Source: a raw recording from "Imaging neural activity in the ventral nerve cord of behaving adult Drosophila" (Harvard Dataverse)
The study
The authors open the dorsal thorax of adult flies so that nerve cord neurons can be imaged by two-photon microscopy while the tethered fly moves its legs on an air-supported ball.

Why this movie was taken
It is one whole trial (23 May 2017, fly 4, 15:09) of many made to assess the functional properties of DNa01, a pair of descending neurons whose axons project to leg neuromeres. Adult female, DNa01 split-GAL4 (SS00731) > GCaMP6s, tdTomato. Left panel: x-z cross-section of the neck connective; 0.145 µm/px horizontally, vertical is depth (scale unknown, spots elongated by the optics). Cyan: GCaMP6s (calcium); red: tdTomato (activity-independent); white: both. Cyan rising relative to red reports calcium; shared shifts or changes suggest tissue motion, which is not corrected. Spots are not individually identified and may include other axons; the fly's left/right is unrecorded. Right panel: infrared side view, one snapshot per frame; yellow is a computed tint on pixels that moved; black where video is missing (covered 0.7-235.5 s). Steps and walking direction are not resolved. 325 frames, 0.727 s apart, each the mean of 2 scans, smoothed. Behaviour is spontaneous; the flow sensor shows no air puff.

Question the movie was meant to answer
Does calcium in these axons change over the trial, is it similar in different axons, and does it relate to the fly's movement?

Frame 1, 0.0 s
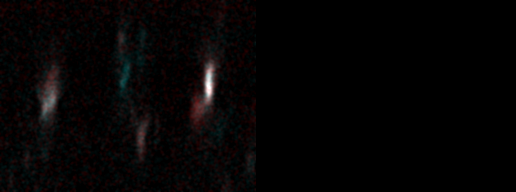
The descending axons are cut in cross-section where they run through the neck connective, the cable carrying commands from brain to nerve cord. DNa01 is one neuron per side; its cell body and dendrites lie in the brain, and its axon projects to the leg neuromeres, where it can influence the motor circuits. When such a neuron fires, voltage-gated channels admit calcium, GCaMP6s binds it and brightens within a few hundred milliseconds, then fades over a second or more. That blurs single spikes into a measure of recent firing, while tdTomato reports only how much axon is in focus. The trial asks whether this calcium rises when the fly moves, and whether the two sides rise together.

Two strong lateral profiles, about 23 µm apart, flank weaker ones near the midline. The lateral pair is probably the left and right DNa01 axons, though the extra profiles show that other labelled axons may be present; DNa01 split-GAL4 expression is known to include a few off-target cell types (PMC12279373). One lateral axon carries strong GCaMP6s and tdTomato, with a tdTomato-rich neighbour beside it; its opposite is dimmer in both. A central profile is GCaMP6s-dominated, which could mean higher calcium or simply more sensor than tdTomato. Without an earlier baseline or behaviour video, neither activity nor movement can be judged yet.

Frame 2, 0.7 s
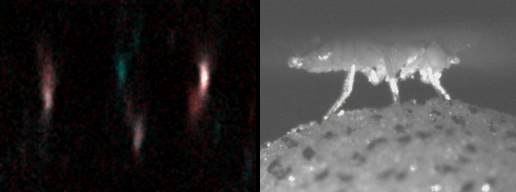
The fly is standing with its visible legs planted on the ball. The motion tint barely marks the leg edges, so there is little sign of movement, although a single snapshot cannot show what the legs did just before.

Both lateral axons look more tdTomato-weighted than before, as if GCaMP6s had lost some calcium on the two sides together. That would fit the sensor decaying after earlier firing, which the missing first video frame leaves untested. The lower midline profile goes the other way, gaining GCaMP6s relative to tdTomato, so the change is not a uniform dimming of the green sensor.

All the profiles also shift slightly in the same direction, so the connective itself moved. Small displacements could bring different parts of closely packed axons into the section, so I take the paired decline as provisional until it persists. The GCaMP6s-dominated central profile keeps its balance, making a stable expression difference somewhat more likely than a brief calcium rise.

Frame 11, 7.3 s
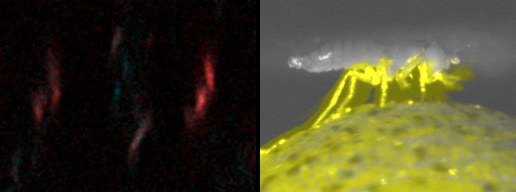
Both lateral axons probably lose calcium while the fly stands still, and this settles the provisional reading. From 0.7 to about 4.4 s their GCaMP6s fades while tdTomato stays strong, and they remain tdTomato-dominated through 5.8 s. Decay over a few seconds on both sides fits the sensor clearing calcium after earlier shared firing, although that firing was not seen. The GCaMP6s-dominated central profile changes much less, so general loss of the sensor signal is unlikely. The lower midline profile's earlier gain in GCaMP6s does not last.

By 7.3 s the fly has abruptly begun to move its legs, and the ball moves beneath it. Neither lateral axon shows a clear GCaMP6s rise yet. If DNa01 fired just at onset, the slow sensor may not have caught up, so this does not exclude a role in movement. The axon profiles bend, separate and shift together, probably because leg movement strains the connective during scanning, which makes small intensity changes here unreliable.

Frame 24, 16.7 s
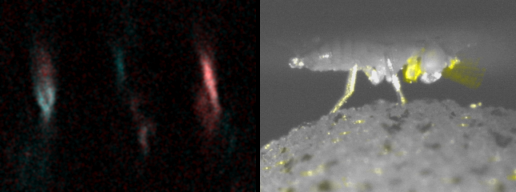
DNa01's two sides are probably being recruited at different times within one bout of leg movement. The lateral axon with weaker tdTomato gains GCaMP6s by 8.0 s, within a second of the first moving view, is GCaMP6s-rich by 9.4 s and keeps this to 16.7 s. Its opposite stays tdTomato-dominated through 10.2 s, then starts to rise at 10.9 s and climbs unevenly toward balance, peaking at 15.3 s. The lag between the sides is about 3 s. Tissue motion bends and splits the profiles, but cannot easily explain lasting changes in sensor balance when the midline profiles show no matching rise.

A common arousal signal alone would not predict this offset. In other work, left-right differences in DNa01 activity accompany turning toward the more active side (PMC12778575), so a steering command is plausible, but walking direction cannot be read here.

By 16.7 s the ball has stopped and the hind and middle legs stand, while motion remains near the head and forelegs, perhaps foreleg rubbing. The later-rising axon has begun to lose GCaMP6s, and did so while the legs still moved at 16.0 s, so the stop alone need not be the cause. Its opposite remains high, consistent with slow sensor decay or continued firing.

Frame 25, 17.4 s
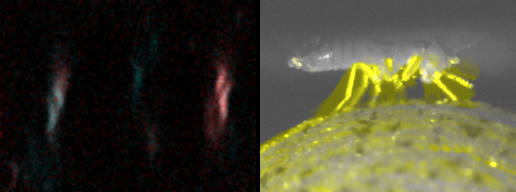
The fly returns from its brief stand to whole-leg movement, probably walking: all the visible legs now move and the ball turns beneath them, whereas moments ago motion was confined to the head and forelegs. DNa01's two sides enter this new bout in different calcium states. The lateral axon that rose first still carries strong GCaMP6s, so its calcium stayed raised across the pause, through either continued firing or slow sensor decay. Its opposite remains tdTomato-dominated, with a sensor balance almost unchanged from the stand.

The restart therefore brings no clear new calcium rise on either side yet. All the profiles slide the same way by about 1-2 µm and the tdTomato-rich axon appears split, as expected if the restarting legs tug the connective during scanning. The GCaMP6s-dominated central profile shifts without brightening. With the sensor's lag, firing that began at the restart could still be invisible.

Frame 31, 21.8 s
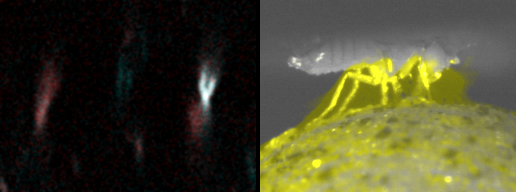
DNa01's two sides have exchanged calcium states while the legs keep moving and the ball keeps turning, so their firing probably shifted from one side to the other. The axon that was tdTomato-dominated at restart begins to gain GCaMP6s at 18.2 s, within about a second of the legs restarting, and rises until GCaMP6s slightly outweighs tdTomato by 21-22 s. Its opposite is still GCaMP6s-rich at 18.2 s, then fades over about 3 s and is tdTomato-dominated by 20.4 s, as expected from sensor decay if firing fell just after the restart.

Tissue motion still splits the profiles, but cannot easily drive the two sensor balances in opposite directions. The tdTomato-rich neighbour touching the rising axon gains little GCaMP6s, and the central profile stays much the same.

A shared walking or arousal drive alone would not explain this exchange. A change in turning direction would fit DNa01's steering role known from other work, but remains a guess here.

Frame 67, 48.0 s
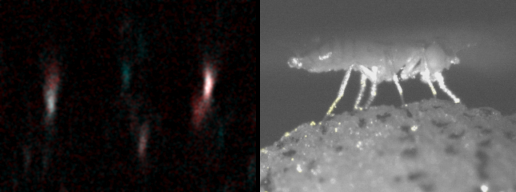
DNa01's opposite axon regains calcium before the neighbour-side axon loses any, so the two sides overlap for several seconds instead of exchanging cleanly. The axon beside the tdTomato-rich neighbour stays GCaMP6s-rich from 21.8 s to about 38 s, much longer than sensor decay alone would allow, so it probably kept firing. Its opposite, apart from a short rise near 24 s, is tdTomato-dominated until about 31 s, then climbs over roughly 5 s and is GCaMP6s-rich by 37.1 s, holding this until the stop.

The neighbour-side axon then dips three times, most deeply at 40.0 s, when GCaMP6s is about half of tdTomato, and again at 42.9 and 45.8-46.5 s, recovering almost to balance in between. Intermittent firing on this side beside sustained firing on the other would fit. The central profile stays GCaMP6s-dominated and the legs and ball keep moving, with a short slowing at 38.5 s, so each side carries its own signal in addition to any movement-linked one. Alternating steering commands would fit, but turns cannot be read here.

The ball slows sharply at 47.2 s and the fly stands at 48.0 s. Both axons are losing GCaMP6s, so this stop brings no sign of renewed firing on either side.

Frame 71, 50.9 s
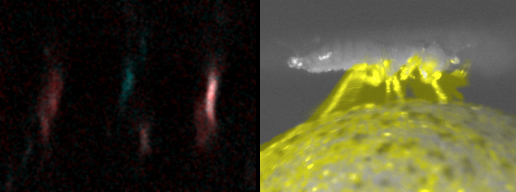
DNa01 calcium falls on both sides while the fly stands, and one side may be starting to fire again as the legs restart. The opposite axon goes from near-balanced to tdTomato-dominated by 50.2 s, a fall over about 2 s that fits sensor clearance after its firing dropped. The axon beside the tdTomato-rich neighbour loses GCaMP6s in parallel and is tdTomato-dominated by 49.4 s. A fall on both sides together, in axons that had been following separate courses, suggests that standing removes a drive they share. In other recordings DNa01 hyperpolarises when the fly briefly stops (PMC12279373).

The fly stays planted through 49.4 s, shifts its legs at 50.2 s with the ball nearly still, and by 50.9 s all visible legs move and the ball turns. Only the neighbour-side axon's core regains GCaMP6s then, while its opposite continues to fall. One frame during tissue motion is weak evidence. If the rise persists, this restart recruits one side first, and the sensor's lag leaves open whether firing began before or after the legs moved.

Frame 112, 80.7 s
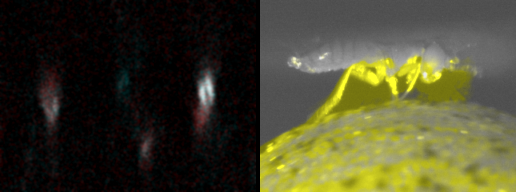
DNa01's two sides often carry raised calcium together in this bout, so their earlier exchanges were not a fixed rule, yet the opposite side still swings up and down. The neighbour-side axon's tentative rise at restart proves real: its GCaMP6s nearly matches tdTomato by 53.1 s and mostly stays near or above balance through 80.7 s. That is too long for one brief burst to decay, so it probably keeps firing. Its opposite is recruited later, reaching balance by 54.5 s, about 3 s after the restart. It then peaks around 60, 68 and 78 s and sinks to tdTomato-dominated around 62.5 and 73.4 s, so it probably fires in bouts several seconds long.

At each of those peaks the neighbour-side axon dips slightly, which suggests a weak push-pull between the sides on top of a shared rise. The legs and ball move throughout, so a walking drive could lift both sides while a side-specific input sets their difference. That is a guess, since turns cannot be read. Tissue motion still splits the profiles, but the tdTomato-rich neighbour gains little GCaMP6s and the central profile does not brighten, arguing against a general sensor gain.

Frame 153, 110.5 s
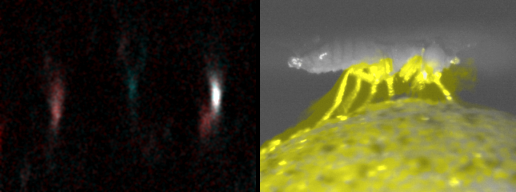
DNa01's two sides separate again, and a brief stand fails to empty the more active one. The opposite axon is already losing GCaMP6s at 82.1 s with the legs still moving. The fly then stands on a still ball at 82.9-83.6 s and restarts by 84.3 s. The opposite axon keeps falling to tdTomato-dominated through this pause, whereas the neighbour-side axon slips only slightly. A stand of about 1.5 s may be too short for this sensor to clear, so the stop does not show whether that axon stopped firing.

Once movement resumes, the neighbour-side axon holds strong GCaMP6s in every view to 110.5 s, far longer than decay from an earlier burst would allow, so it probably keeps firing. Its opposite stays mostly tdTomato-dominated, with its clearest rises toward balance peaking at 95.9 and 103.9 s and each fading over several seconds. That looks like weaker, intermittent firing. The legs and ball move throughout these swings, so movement alone does not set this axon's calcium. A lasting bias toward one side, perhaps for steering, would fit, but turns cannot be read.

The neighbour-side axon's compact brightness at 110.5 s is weak evidence of more firing, because its split halves have merged and both labels are bright. The lower midline profile comes and goes in both labels from view to view, so it probably moves in and out of the section.

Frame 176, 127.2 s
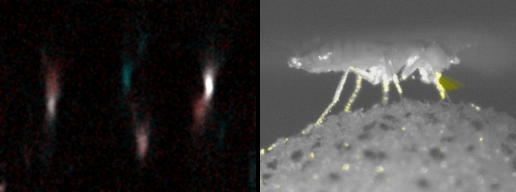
DNa01's two sides briefly swap calcium states while the legs and ball keep moving, so the neighbour-side bias described last time is not unbroken. That axon is GCaMP6s-rich at 116.3 s, falls from 117.8 s, is tdTomato-weighted at 119.2 s and nears balance again by 121.4 s. Its opposite, which had already paled partly at 112-115 s, becomes GCaMP6s-rich in its lower part at 118.5-120.7 s, stays paler there at 121.4 s and is tdTomato-dominated again by 122.1 s. The whole swap lasts about 4 s, which fits firing pausing on one side while the other fires, within the sensor's kinetics. Tissue motion splits the profiles but would not readily drive the two balances in opposite directions, and the central profile holds steady. A brief reversal of steering drive would fit, though turns cannot be read.

By 127.2 s the fly stands on a still ball, with motion left mainly near a foreleg. The neighbour-side axon stays bright in both labels, and its opposite is paler below, so calcium has not yet cleared.

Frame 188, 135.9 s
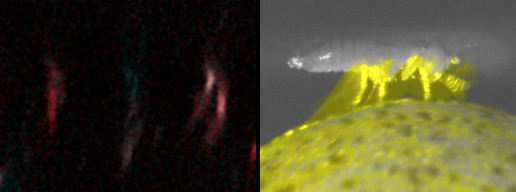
DNa01 calcium drains from both sides during a quiet stand, and the neighbour-side axon probably begins to refill as whole-leg movement resumes. That axon loses most of its excess GCaMP6s within about 3 s and is strongly tdTomato-dominated by 133.0 s, while its opposite reddens toward tdTomato over the same period. The time course fits sensor clearance after firing dropped on both sides, and the central profile stays GCaMP6s-dominated, so the sensor signal was not lost generally.

At 134.5 s only the forelegs and head region move, perhaps grooming, with the other legs planted. The axon profiles split, yet both sides stay tdTomato-dominated. Tissue motion alone therefore need not mimic a calcium rise, and this foreleg movement brings no detectable DNa01 recruitment so far.

By 135.9 s all visible legs and the ball move, and the neighbour-side axon pales in both its split parts while its opposite does not. This resembles the 50.9 s restart, but needs later frames to confirm it.

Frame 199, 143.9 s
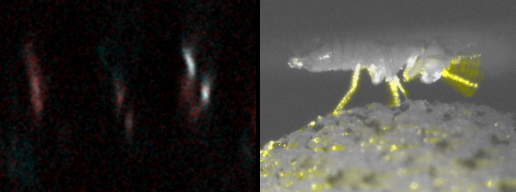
The neighbour-side DNa01 axon was indeed recruited at this restart: its GCaMP6s nearly matches tdTomato within 1.5 s, stays high while the legs and ball move, and slightly outweighs tdTomato by 142.5 s. Such a sustained climb suggests continued firing. Its opposite lags, still tdTomato-dominated at 137.4 s, paling from 138.1-138.8 s and coming nearer balance around 140.3-141.0 s before becoming tdTomato-weighted again. That fits weaker, later firing on this side, starting about 2 s after the other. This side order matches the 50.9 s restart but reverses the first bout, so restarting need not recruit one side first.

By 143.9 s the ball has almost stopped and the hind and middle legs nearly stand, while a foreleg reaches out and moves ahead of the head. The neighbour-side axon remains GCaMP6s-rich in both split parts, either because the sensor has not cleared or because firing continues. All the profiles have slid together by about 1-3 µm since 142.5 s, but the touching neighbour stays tdTomato-rich, so tissue motion alone is unlikely to explain this high signal.

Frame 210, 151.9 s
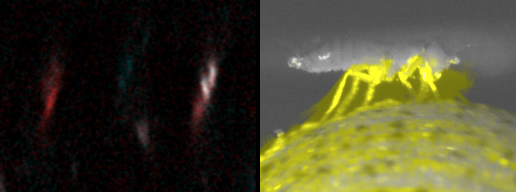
The neighbour-side DNa01 axon empties of calcium during a short stand and probably begins to refill just after the legs restart. The near-stop at 143.9 s was brief: by 144.6 s all visible legs and the ball move again, and this axon stays GCaMP6s-rich, so continued firing across that pause is plausible but not separable from slow decay. The ball is nearly still again by 146.1 s. The axon is still bright at first, tilts toward tdTomato by 148.3-149.0 s and is tdTomato-dominated at 150.5 s, a fall over about 4 s that fits sensor clearance. Head-region and foreleg movements early in this stand do not prevent it.

At 151.2 s the legs and ball move but the axon has not yet paled. By 151.9 s both of its split parts approach balance while the touching neighbour stays tdTomato-rich, so the calcium rise appears within a second of the first moving view. One frame needs confirmation.

The opposite axon loses its residual calcium and is strongly tdTomato-dominated through the stand and restart; even the brief movement at 144.6-145.4 s does not lift it, so movement alone does not recruit it.

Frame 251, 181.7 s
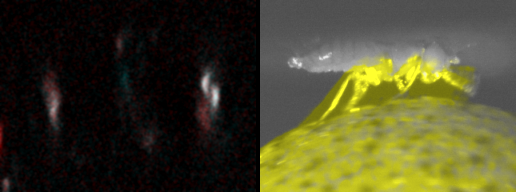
The neighbour-side DNa01 axon was recruited at the restart: by 153.4 s its GCaMP6s matches or outweighs tdTomato, and it stays at or near that level while legs and ball move. That is too long for one burst to decay, so it probably keeps firing. Its opposite joins later and more weakly, paling only from 155.5 s, about 4 s after the legs restarted.

From 162.8 to about 169 s the two tilt in opposite directions: the opposite axon's lower part becomes GCaMP6s-rich, most strongly at 165.7 s, while the neighbour-side axon slips slightly toward tdTomato. At 6 s this outlasts the swap at 119.2 s and the neighbour-side dip is shallower, so here both sides probably fire, with the balance shifted toward the opposite one. By 172-176 s this has reversed, with the opposite tdTomato-dominated before it partly regains GCaMP6s by 181.7 s. A shared walking drive plus fluctuating side-specific input, perhaps for steering, would fit, but turns cannot be read.

The opposite profile again gains GCaMP6s mainly below, so its tdTomato-rich upper part may be a separate axon. At 176.6 s the neighbour-side halves, about 3-4 µm apart, share one sensor balance, as expected if averaged scans caught one moving axon twice.

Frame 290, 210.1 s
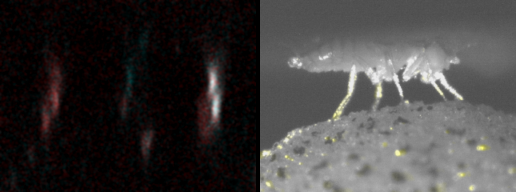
The neighbour-side DNa01 axon probably keeps firing through most of this long bout of leg and ball movement, while its opposite is recruited intermittently. The neighbour-side axon stays GCaMP6s-rich at 182.4-193.3 s. Its opposite falls from nearer balance to tdTomato-dominated by 187-188 s.

The two then tilt in opposite directions twice. At 194.8-197.0 s the opposite axon's lower part becomes GCaMP6s-rich while the neighbour-side axon slips toward tdTomato, and by 198.4 s both have largely reverted. At 205.7-207.2 s the pattern returns: the neighbour-side axon dips and its opposite nears balance, peaking at 206.4 s before falling away. With the swaps at 119.2 s and 163-169 s, and the central profile still GCaMP6s-dominated, isolated noise becomes unlikely. Each lasts about 3-4 s, which would fit brief changes in steering drive, though turns cannot be read.

The fly slows at 209.3 s and stands with its legs planted on a nearly still ball by 210.1 s. The neighbour-side axon has recovered to near balance and not yet emptied, whereas its opposite is tdTomato-dominated. As the stop is under a second old, slow sensor clearance and continued firing both remain possible.

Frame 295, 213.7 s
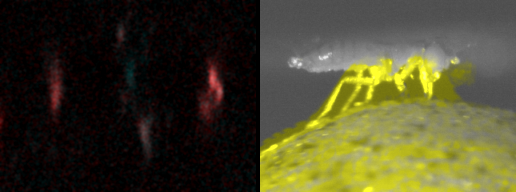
The neighbour-side DNa01 axon empties of calcium while the fly stands still, which favours slow sensor clearance over continued firing as the reason it was bright at 210.1 s. From near balance, it tilts toward tdTomato by 210.8-211.5 s and is tdTomato-dominated by 213.0 s, while tdTomato stays strong. This fall over about 3 s matches the earlier stands, with the legs planted and the ball still throughout. Its opposite starts tdTomato-dominated and drains further, and the central profile keeps its GCaMP6s, so the sensor signal was not lost generally.

By 213.7 s all visible legs and the ball move abruptly, yet neither lateral axon has clearly paled. The neighbour-side axon had begun to refill in the first view of whole-leg movement at 50.9 and 135.9 s, but not at 7.3 or 151.2 s. A spread of about one view is what the sensor's lag and this sampling would produce, so these restarts cannot show whether DNa01 firing precedes the legs. In electrical recordings from other flies, DNa01 depolarises just before steering (PMC12279373). The lower midline profile fades and returns while an upper one appears in both labels, probably as tissue moves through the section.

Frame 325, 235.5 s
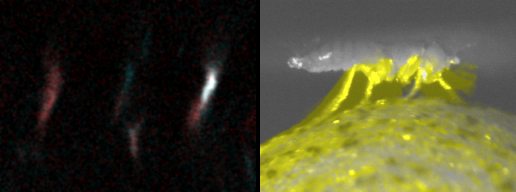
The neighbour-side DNa01 axon is recruited after this restart too: it had not paled at 213.7 s, but begins to gain GCaMP6s at 214.4 s, one view later, and its GCaMP6s matches tdTomato by 217.3 s. That restart was therefore probably caught within the sensor's lag, which leaves open whether firing led or followed the legs. Its opposite also rises at first, but stalls at about half of balance. The neighbour-side axon is GCaMP6s-rich at 219-222 s and from 227.5 to 235.5 s, so it probably fires through most of this bout, with legs moving in every view.

At 223.9-225.3 s the two sides swap again: the neighbour-side axon slips toward tdTomato while its opposite becomes GCaMP6s-rich below, as leg and ball movement briefly lessens and then recovers. This largely reverses by 226.8 s. The opposite axon then rises a second time, peaking at 229.7 s and gone by 231.9 s, without any fall on the neighbour side, so the two are not locked in opposition. The opposite's upper part stays tdTomato-rich even then, supporting a separate axon there.

Across the trial, calcium drains during most stands and usually returns with movement, but each side follows its own course. A movement-linked drive plus side-specific input, perhaps for steering, fits best, though turns cannot be read.

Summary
DNa01 neurons carry commands from the brain to leg circuits in the nerve cord. In their probable left and right axons, GCaMP6s reports recent firing with a lag of up to seconds, against the calcium-independent tdTomato. Both axons lost calcium as the fly stood early on (0-6.5 s). After movement began at 7.3 s, the opposite axon rose by 8.0 s and the neighbour-side axon, beside a tdTomato-rich profile, from 10.9 s. The sides exchanged high calcium around 18-22 s. The opposite axon was high again from 37 to 47 s, overlapping with a neighbour side that dipped repeatedly, and both were often raised together at 53-81 s. From then on the neighbour-side axon usually dominated during movement, while its opposite was recruited intermittently, with opposed tilts near 119, 163-169, 195-197, 206 and 224-225 s. During stands at 48-50, 127-135, 146-150 and 210-213 s, raised calcium roughly halved in 1.5-2 s, then returned after the legs restarted; a stand of only about 1.5 s at 82.9-83.6 s barely lowered the neighbour side. Movement-linked drive plus side-specific input is the simplest explanation, though the brain inputs were not observed.

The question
This movie answers it partly. Calcium almost certainly changes: the sensor balance shifts several-fold for seconds while the central profile stays comparatively steady. The two lateral axons are not simply alike. They fall together in stands, yet within sustained movement their sensor balances vary in opposite directions (correlation about -0.75). Calcium relates to movement, as it drains in stands (133.0, 150.5, 213.0 s) and refills within about a second of most restarts (50.9, 135.9, 151.9, 214.4 s). Two trials from other flies also show lower calcium in stands. Yet movement does not fix either side's level. Unresolved are the axons' identities, turning direction, and whether firing leads or follows leg movement. Uncorrected tissue motion limits trust in single-frame changes.

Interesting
First, DNa01's sides tilt in opposite directions for about 3-6 s during continuous movement (119, 163-169, 195-197, 206, 224-225 s). This could reflect reciprocal inhibition or opposed steering inputs; in other work left-right DNa01 differences track rotational velocity (PMC12778575). I am confident in the pattern in this trial, less in the cause. It need not be fixed wiring: the opposite axon also rises without a neighbour-side fall at 229.7 s, and trials from two other flies show no comparable opposition. Paired recordings with tracked ball rotation, and silencing candidate inhibitory inputs, would test it.

Second, foreleg and head-region movement during stands, possibly grooming, brings no evident recruitment: both sides stay tdTomato-dominated at 134.5 s, and the neighbour-side axon drains through similar movement at 146.1-148.3 s. DNa01 may serve walking rather than leg movement in general. Confidence is low to moderate, with few episodes. Scoring many grooming and walking bouts would test it.

Third, the neighbour-side axon leads or dominates at every restart from 50.9 s, though its opposite led the first bout. This could be a lasting turning bias, or unequal sensor expression or sampling. I am fairly sure of the imbalance, unsure of its source. Per-axon baseline normalisation, repeated trials and imposed turns in both directions would separate these.

